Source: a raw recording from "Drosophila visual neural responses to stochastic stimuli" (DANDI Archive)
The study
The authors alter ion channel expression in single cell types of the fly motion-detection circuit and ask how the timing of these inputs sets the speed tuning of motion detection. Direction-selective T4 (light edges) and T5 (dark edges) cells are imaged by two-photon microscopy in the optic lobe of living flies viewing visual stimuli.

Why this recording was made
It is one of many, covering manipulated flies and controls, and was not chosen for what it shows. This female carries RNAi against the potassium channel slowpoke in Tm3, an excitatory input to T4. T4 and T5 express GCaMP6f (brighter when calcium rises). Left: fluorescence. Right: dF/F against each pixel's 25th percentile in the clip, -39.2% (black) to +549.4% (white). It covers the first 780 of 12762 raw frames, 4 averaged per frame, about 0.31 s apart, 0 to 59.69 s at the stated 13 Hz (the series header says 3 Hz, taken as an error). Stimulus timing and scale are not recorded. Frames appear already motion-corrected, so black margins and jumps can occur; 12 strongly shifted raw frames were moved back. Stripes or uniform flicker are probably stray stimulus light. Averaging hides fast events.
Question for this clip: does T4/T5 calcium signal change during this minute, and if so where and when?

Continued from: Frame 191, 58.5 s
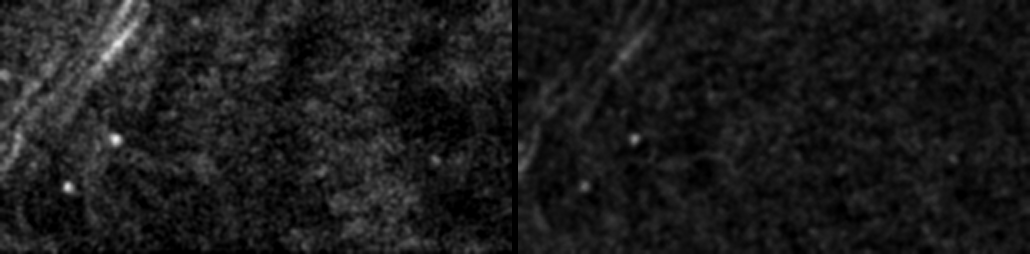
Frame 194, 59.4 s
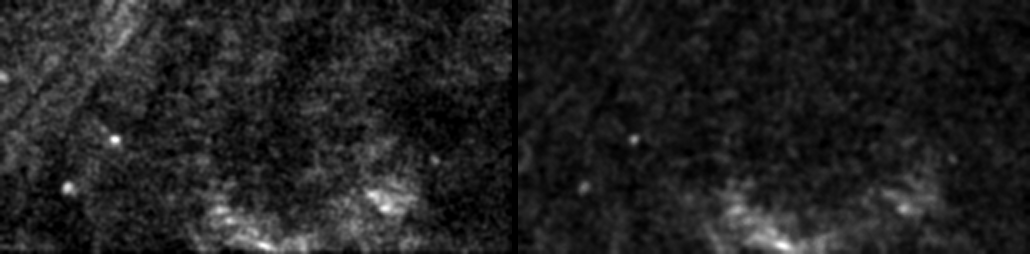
Another strong local calcium rise begins in the T4/T5 arbors, at the same field edge where the 11.1 s episode started. At 58.8 s this edge is quiet. By 59.1 s a small patch and weaker haze appear there, and by 59.4 s two groups of neurites are bright in both panels: an oblique band of swellings at the edge and a separate cluster reaching inward from where the small patch had been. dF/F approaches its maximum only in part of the band, and most other neuropil stays low.

The parallel neurites fade over the same 0.9 s, repeating the order before 11.1 s and supporting the lead-in suggested at 58.5 s. Both compact spots hold position, so sideways drift is a poor explanation, though a depth change could dim the neurites while revealing others. The patch farther from the parallel neurites again leads, and the background light is climbing, so this looks like a repeat of the bright edge of 11 s.

Such an edge could recruit these neighbouring columns in turn. Without a comparison of response timing and speed against control flies, any Tm3 slowpoke effect remains untested.

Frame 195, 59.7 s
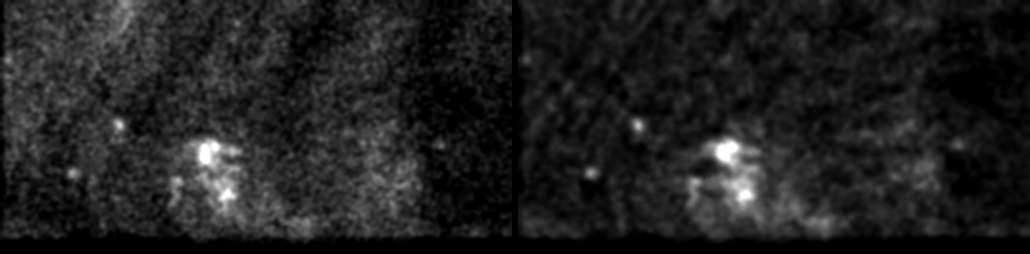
The T4/T5 calcium rise is moving inward from the field edge, as it did after 11.1 s. Within 0.3 s, the inner end of the oblique band brightens to saturation in dF/F, and a second, larger swelling saturates deeper in the neuropil, where dF/F was near baseline. The band's outer end and the separate cluster fade to haze.

Both compact spots shift together by about 6% of the field height, so the tissue or its registration moved. Allowing for that shift, the lower swelling matches the band's inner end, but the deeper one lies well inward of anything bright at 59.4 s. Sideways movement therefore cannot explain the advance, although this frame is blurred and a depth change remains possible. The deeper swelling lies close to sites that were driven at 11.7 s and 23.4 s.

This makes five sweeps: strong ones at 11, 33 and 59 s, when the background light was rising, and weaker ones at 23 and 46 s, when it was falling. Alternating bright and dark edges recruiting neighbouring columns would give this pattern. Any effect of Tm3 slowpoke knockdown would need a comparison with control flies.

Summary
T4 and T5 extract motion direction by comparing signals from neighbouring visual points. T4 reports light edges, partly through Tm3, and T5 dark edges. GCaMP6f reports the resulting calcium. For most of the minute the labelled arbors stayed low, as at 28.6 s. Five brief sweeps broke this quiet. At 11.1 to 13.5 s a bright site crossed the field from one edge at a steady pace, each place rising and then decaying as the next lit up. At 23.1 to 24.9 s a weaker sweep repeated that path and direction. At 33.2 to 35.4 s a strong sweep ran the opposite way through a neighbouring strip of neuropil, and at 45.5 to 47.1 s a faint one followed it. At 59.1 s a strong sweep began again at the first edge. An even background light rose during the three strong sweeps and fell during the two weak ones, as stray light from alternating bright and dark edges would. Landmarks stayed in register apart from brief jolts, chiefly at 11.7 and 59.7 s. Slow depth drift probably explains why the compact spots seen at 0.0 s faded while another pair emerged beside the parallel neurites.

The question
Yes. T4/T5 calcium changes five times, each time in a narrow band of neighbouring neurites that crosses most of the field in about 2 s. Tissue movement does not explain this: the pace is steady, the directions reverse, and sites decay in place. The activity is very probably driven by the stimulus, because other flies of this dataset, including an unmanipulated control, show the same light steps and calcium activity at similar times. The strong sweeps probably reflect T4 and the weak ones T5, but this is inferred from the background light; the stimulus log is missing and the label does not separate the two. One fly cannot show an effect of Tm3 slowpoke knockdown.

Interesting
1. Opposite sweeps used separate strips: almost no tissue driven strongly at 11 s was driven strongly at 33 s. This fits lobula plate layers, each receiving T4 and T5 tuned to one direction (PMC5582866). Confidence is moderate to high; the layers cannot be named. Map direction tuning across all four directions, with an anatomical marker for the layers.

2. Sweeps during rising light were several times larger than those during falling light in both strips. T4 and T5 could differ in expression, focus or contrast response, or knockdown could alter T4. Another fly of the same genotype shows a falling-light sweep about as strong as its first rising-light one, so this may be particular to the fly or plane. Confidence in any cause is low. Compare ON and OFF responses across many knockdown and control flies.

3. The parallel neurites brightened around all three rising-light sweeps (9.8, 32.6 and 58.5 s) but not at 23 or 46 s. They could be T4 neurites serving other columns, or a depth shift that recurs with bright edges could reveal them. The timing is fairly secure, the identity is not. Label T4 alone and add a calcium-insensitive red marker.

